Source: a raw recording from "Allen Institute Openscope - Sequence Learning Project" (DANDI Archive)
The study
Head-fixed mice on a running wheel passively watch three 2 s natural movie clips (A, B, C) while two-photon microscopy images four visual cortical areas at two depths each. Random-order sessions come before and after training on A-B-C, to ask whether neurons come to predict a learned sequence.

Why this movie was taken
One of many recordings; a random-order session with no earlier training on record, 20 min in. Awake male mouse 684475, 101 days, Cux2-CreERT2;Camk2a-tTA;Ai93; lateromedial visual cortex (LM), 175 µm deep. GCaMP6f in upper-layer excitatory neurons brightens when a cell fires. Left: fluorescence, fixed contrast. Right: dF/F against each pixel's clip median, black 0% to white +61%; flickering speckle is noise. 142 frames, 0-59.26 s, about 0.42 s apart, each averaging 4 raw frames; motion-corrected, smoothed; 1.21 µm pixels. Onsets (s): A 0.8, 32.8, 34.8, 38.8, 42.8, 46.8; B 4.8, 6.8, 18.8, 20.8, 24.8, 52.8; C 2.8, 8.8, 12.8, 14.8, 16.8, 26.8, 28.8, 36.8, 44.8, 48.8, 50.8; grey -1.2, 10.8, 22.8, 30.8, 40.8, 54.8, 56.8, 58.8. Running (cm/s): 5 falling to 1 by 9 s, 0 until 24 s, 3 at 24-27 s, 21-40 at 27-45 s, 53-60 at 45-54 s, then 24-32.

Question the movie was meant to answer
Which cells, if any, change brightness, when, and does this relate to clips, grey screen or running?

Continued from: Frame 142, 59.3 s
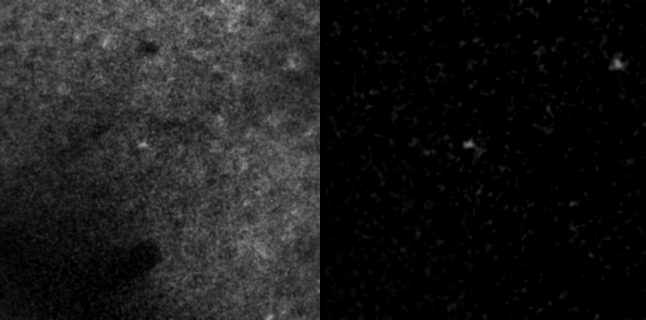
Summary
Layer 2/3 excitatory neurons in LM fired in small, changing groups as each clip played. Spikes admit calcium, which brightens GCaMP6f, and most cells faded within about a second once firing slowed. The population began near baseline (0.0 s). Clip A then drove one set at 0.5-0.9 s into the clip and another at 1.3-1.7 s. Its five later repeats (32.8-48.8 s) recruited overlapping cells: a right-hand soma that reached the display ceiling in all six A clips, a left-hand soma of variable strength, and a top-edge soma slightly later. B began with a soma beside the vessel shadow in all six clips (for example 5.0, 21.0, 53.0 s) and ended with an upper-central soma in all six; a very bright upper-left soma joined in four (6.3, 8.4, 22.3, 54.2 s). C drove an upper corner cell and a vessel-shadow cell at about 1.0-1.6 s in most clips, with two top cells at its end in several. During three consecutive C clips (12.8-18.8 s) these responses dwindled to nothing. Each cell probably follows a feature of the film. Grey was mostly quiet (32.4, 42.0, 57.2 s) apart from sparse, probably spontaneous or offset firing.

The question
Yes for clips, with less certainty for running. Individual somata brighten, and many do so at matching phases of repeated clips: the population's activity sequence correlated 0.43 on average between repeats of the same clip (A 0.76, B 0.50, C 0.33) and -0.04 between different clips, far beyond shuffled clip labels. The right-hand soma in all six A clips is the clearest case. Grey usually silences the population, though a few cells fire late in it (59.3 s). Running is neither needed, since cells responded while the mouse was stationary (13.4, 22.3 s), nor sufficient, since running in grey left them quiet (42.0 s). Its effect on gain stays open: A was never shown to a stationary mouse, and running changed alongside time and clip order. Resting cell and vessel structure stayed stable, so tissue movement is unlikely to explain the main responses, though small depth shifts cannot be excluded. One minute and few repeats limit cell-by-cell claims, and prediction cannot be tested here.

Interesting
1. One A clip was exceptional. At 32.8-34.8 s about ten sites were active per frame, against three to six in the other A clips, and a right-of-centre soma that saturated at 33.6 s stayed below a fifth of the scale-topping rise, or nearly so, in the other five. The A at 42.8 s also followed grey during running, so neither recovery from adaptation nor locomotion alone explains it. A brief change of network state is possible. Moderately sure; test with many repeats and pupil tracking.

2. The right-hand soma's proximal dendrites light with strong firing in all six A clips (for example 34.0, 43.7 s) and fade before the soma. This could reflect back-propagating spikes with faster calcium clearance in thin processes. Fairly sure of the order, although the soma is at the display ceiling at its peak; less sure of the cause. Test with faster, multi-plane imaging and patch recording.

3. The same upper-right cell fires late in two grey periods, before A at 42.8 s and again at 58.4-59.3 s. It could be spontaneously active, or respond slowly to uniform grey; anticipation is unlikely in random order. Sure of the cell's identity, low confidence in the cause; test by aligning its activity to many grey periods of varied length.

